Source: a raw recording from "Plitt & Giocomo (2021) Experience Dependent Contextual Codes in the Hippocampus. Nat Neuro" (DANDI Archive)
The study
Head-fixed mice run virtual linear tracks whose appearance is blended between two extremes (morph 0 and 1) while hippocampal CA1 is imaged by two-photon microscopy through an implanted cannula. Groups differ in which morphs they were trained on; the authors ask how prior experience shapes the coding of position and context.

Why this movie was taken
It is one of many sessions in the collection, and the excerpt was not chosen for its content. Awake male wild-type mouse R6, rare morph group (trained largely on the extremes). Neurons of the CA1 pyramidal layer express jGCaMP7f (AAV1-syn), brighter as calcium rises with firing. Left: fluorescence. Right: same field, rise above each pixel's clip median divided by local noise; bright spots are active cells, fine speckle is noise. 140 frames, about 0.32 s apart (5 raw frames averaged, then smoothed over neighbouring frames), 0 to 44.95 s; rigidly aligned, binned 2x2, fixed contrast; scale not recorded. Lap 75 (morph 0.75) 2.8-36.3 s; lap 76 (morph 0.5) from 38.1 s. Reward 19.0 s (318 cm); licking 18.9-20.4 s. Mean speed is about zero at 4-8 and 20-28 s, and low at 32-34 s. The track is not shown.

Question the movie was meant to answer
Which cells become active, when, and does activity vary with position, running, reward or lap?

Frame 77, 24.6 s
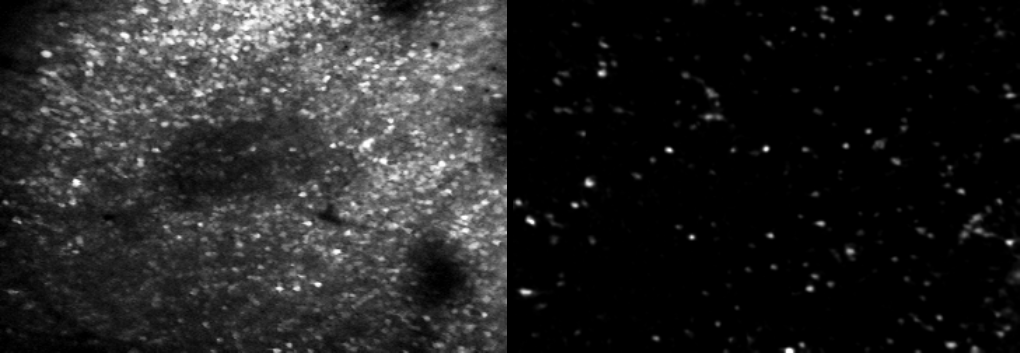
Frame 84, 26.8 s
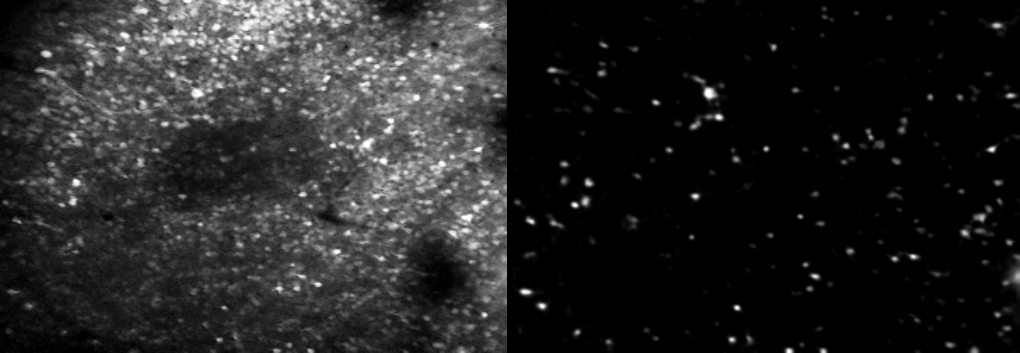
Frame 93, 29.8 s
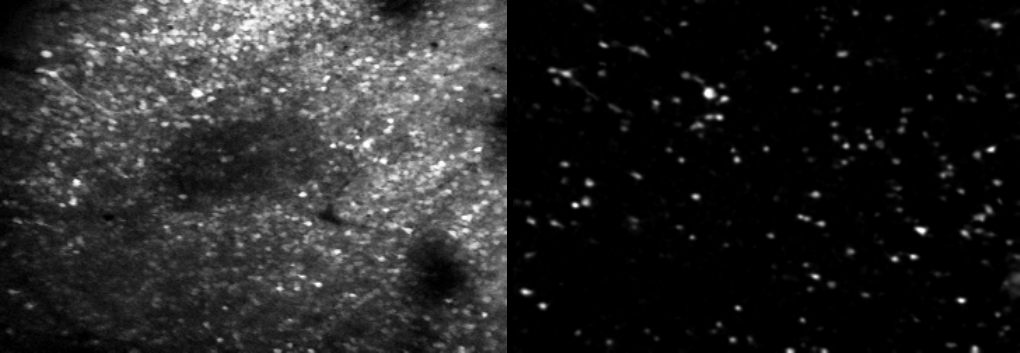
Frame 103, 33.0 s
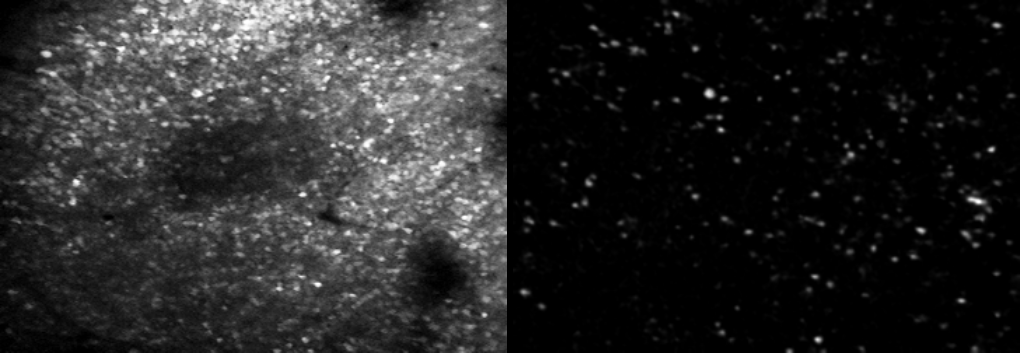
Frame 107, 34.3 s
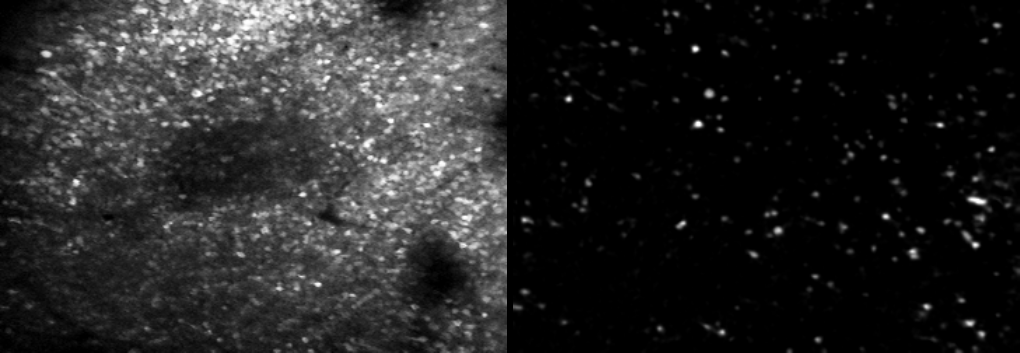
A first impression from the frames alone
Processes of one neuron light up before its soma during quiet rest. At 24.3-24.6 s a thin branched signal is already visible while the soma is weak. The soma brightens from about 24.9 s, is among the brightest by 26.2 s and stays visible for about ten seconds, while the processes fade by about 29.8 s. Backpropagating spikes would normally raise soma and processes together or show the soma first. A lead by the processes could reflect local dendritic events or input-driven calcium before sustained firing, as in plateau-like events that create CA1 fields in other work. Thin processes also load and clear calcium faster. The normalisation by local noise could reveal weak signal in dim processes first, which is the main rival explanation. The long in-plane branches also leave an interneuron possible.

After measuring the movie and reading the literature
Cell body and branch brightened together
In a resting mouse, a hippocampal nerve cell was thought to light up in its fine branches before its body, but measured brightness shows the body and its attached branch starting together to within about half a second, with the branch simply fading sooner.

The claim needs three tests: soma and process onset measured apart, full-rate timing, and assignment of the process to the cell. The first was run and came out against it. The second cannot be run. The third rests on continuity only.

The cell and thin process are real. Activity begins about two seconds before the quoted start, when the soma stands at 8.1 standard deviations and the process at 2.3 (frame 69). In the second, quoted rise, with its baseline reset, both first pass threshold at frame 76, and the soma then climbs faster. Even in the noise-normalised panel the soma is brighter from frame 69. The process therefore leads in 0 of 2 rises of this one cell. The observed lag estimate, -0.3 frame, is what a synthetic zero lag gives; a one-frame lead would have given -1.5 to -0.6.

Some numbers lean the other way. The process is slightly ahead at frames 75-76, within about one standard deviation, and a one-frame lead fits the second rise only a little worse than none. It also peaks six frames before the soma. A lead below about 0.3 s is not excluded: five raw frames were averaged and smoothed over neighbours. Averaging blurs order but would not hide a lead of a frame or more, as the injected leads show. Excerpting to 45 s removes any test of later place fields.

A spot 24 pixels below does brighten earlier, but it was also active at 11-20 s while the soma was silent. I infer another cell or a crossing process.

In another recording from this mouse, one soma-process pair had a testable onset: soma at frame 81, process segments at 82-83. Yet scaled to its own peak, the nearest segment looked ahead. I infer that this is how a fast, small signal can look early. The other movies gave no testable onset.

What survives is sooner fading of the process, in 3 of 3 pairs from one mouse; its cause is untested. Synchronous onset with slower somatic kinetics is reported for CA3 in virtual reality, the nearest paper opened, and slower somatic kinetics for cortical layer 5. Nothing remains as new. The source paper could not be opened; the record concerns population coding.

Verdict: an ordinary soma-and-branch rise, not a process lead, at this resolution.

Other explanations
1. Process leads the soma through a local dendritic or plateau-like event: at 0.32 s or more, contradicted in both rises; below that untested. About 4%.
2. Spot A is a dendritic hot spot with its own early calcium: it neighbours the arbor and later co-varies, but fires at 11-20 s with the soma silent. Another cell or crossing process is likelier. About 4%.
3. Local-noise normalisation reveals dim process first: not needed, since the soma is brighter there from frame 69. Scaling to each structure's own peak can mislead. About 2%.
4. Motion or focus: neighbours have staggered onsets at frames 78 and 85, against a field-wide step. About 2%.
5. Interneuron or pyramidal cell: undecided; concerns identity, not order.

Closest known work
Nearest: PMC13475495 (opened in passages), CA3 pyramidal cells in mice in virtual reality: dendrites generally synchronous with soma, somatic transients rise and decay more slowly. Same here: synchrony and slower soma. Differs: CA1, one focal plane, cell type unknown. Nothing is left as new.
PMC6974354 (opened in passages), V1 layer 5: high coupling, slower soma kinetics; other area.
PMC6428725 (opened in passages), CA1 interneurons: local and soma-coupled dendritic transients at rest; here no local event leading the soma is shown.
PMC6664352 (opened in passages), review: faster calcium decay in proximal dendrite.
PMC12483510 (opened in passages), CA1 place-field formation: somatic imaging cannot identify plateaus.
PMC9640570 (abstract only): local dendritic spikes in PV interneurons at ripples.

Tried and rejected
My first draft said the soma leads slightly. The added tests narrow that to common onset: the late process in the whole-event fit comes from the first rise, while the second gives zero lag. Far process ROI near (168-175,74): dominated by another bright cell, dropped. Second thin process in the main movie (72-87, 88-98): up by frame 82, well before the soma at (53,73), but close in time to cells at (40,70) and (62,83); owner unclear, so counted neither way.

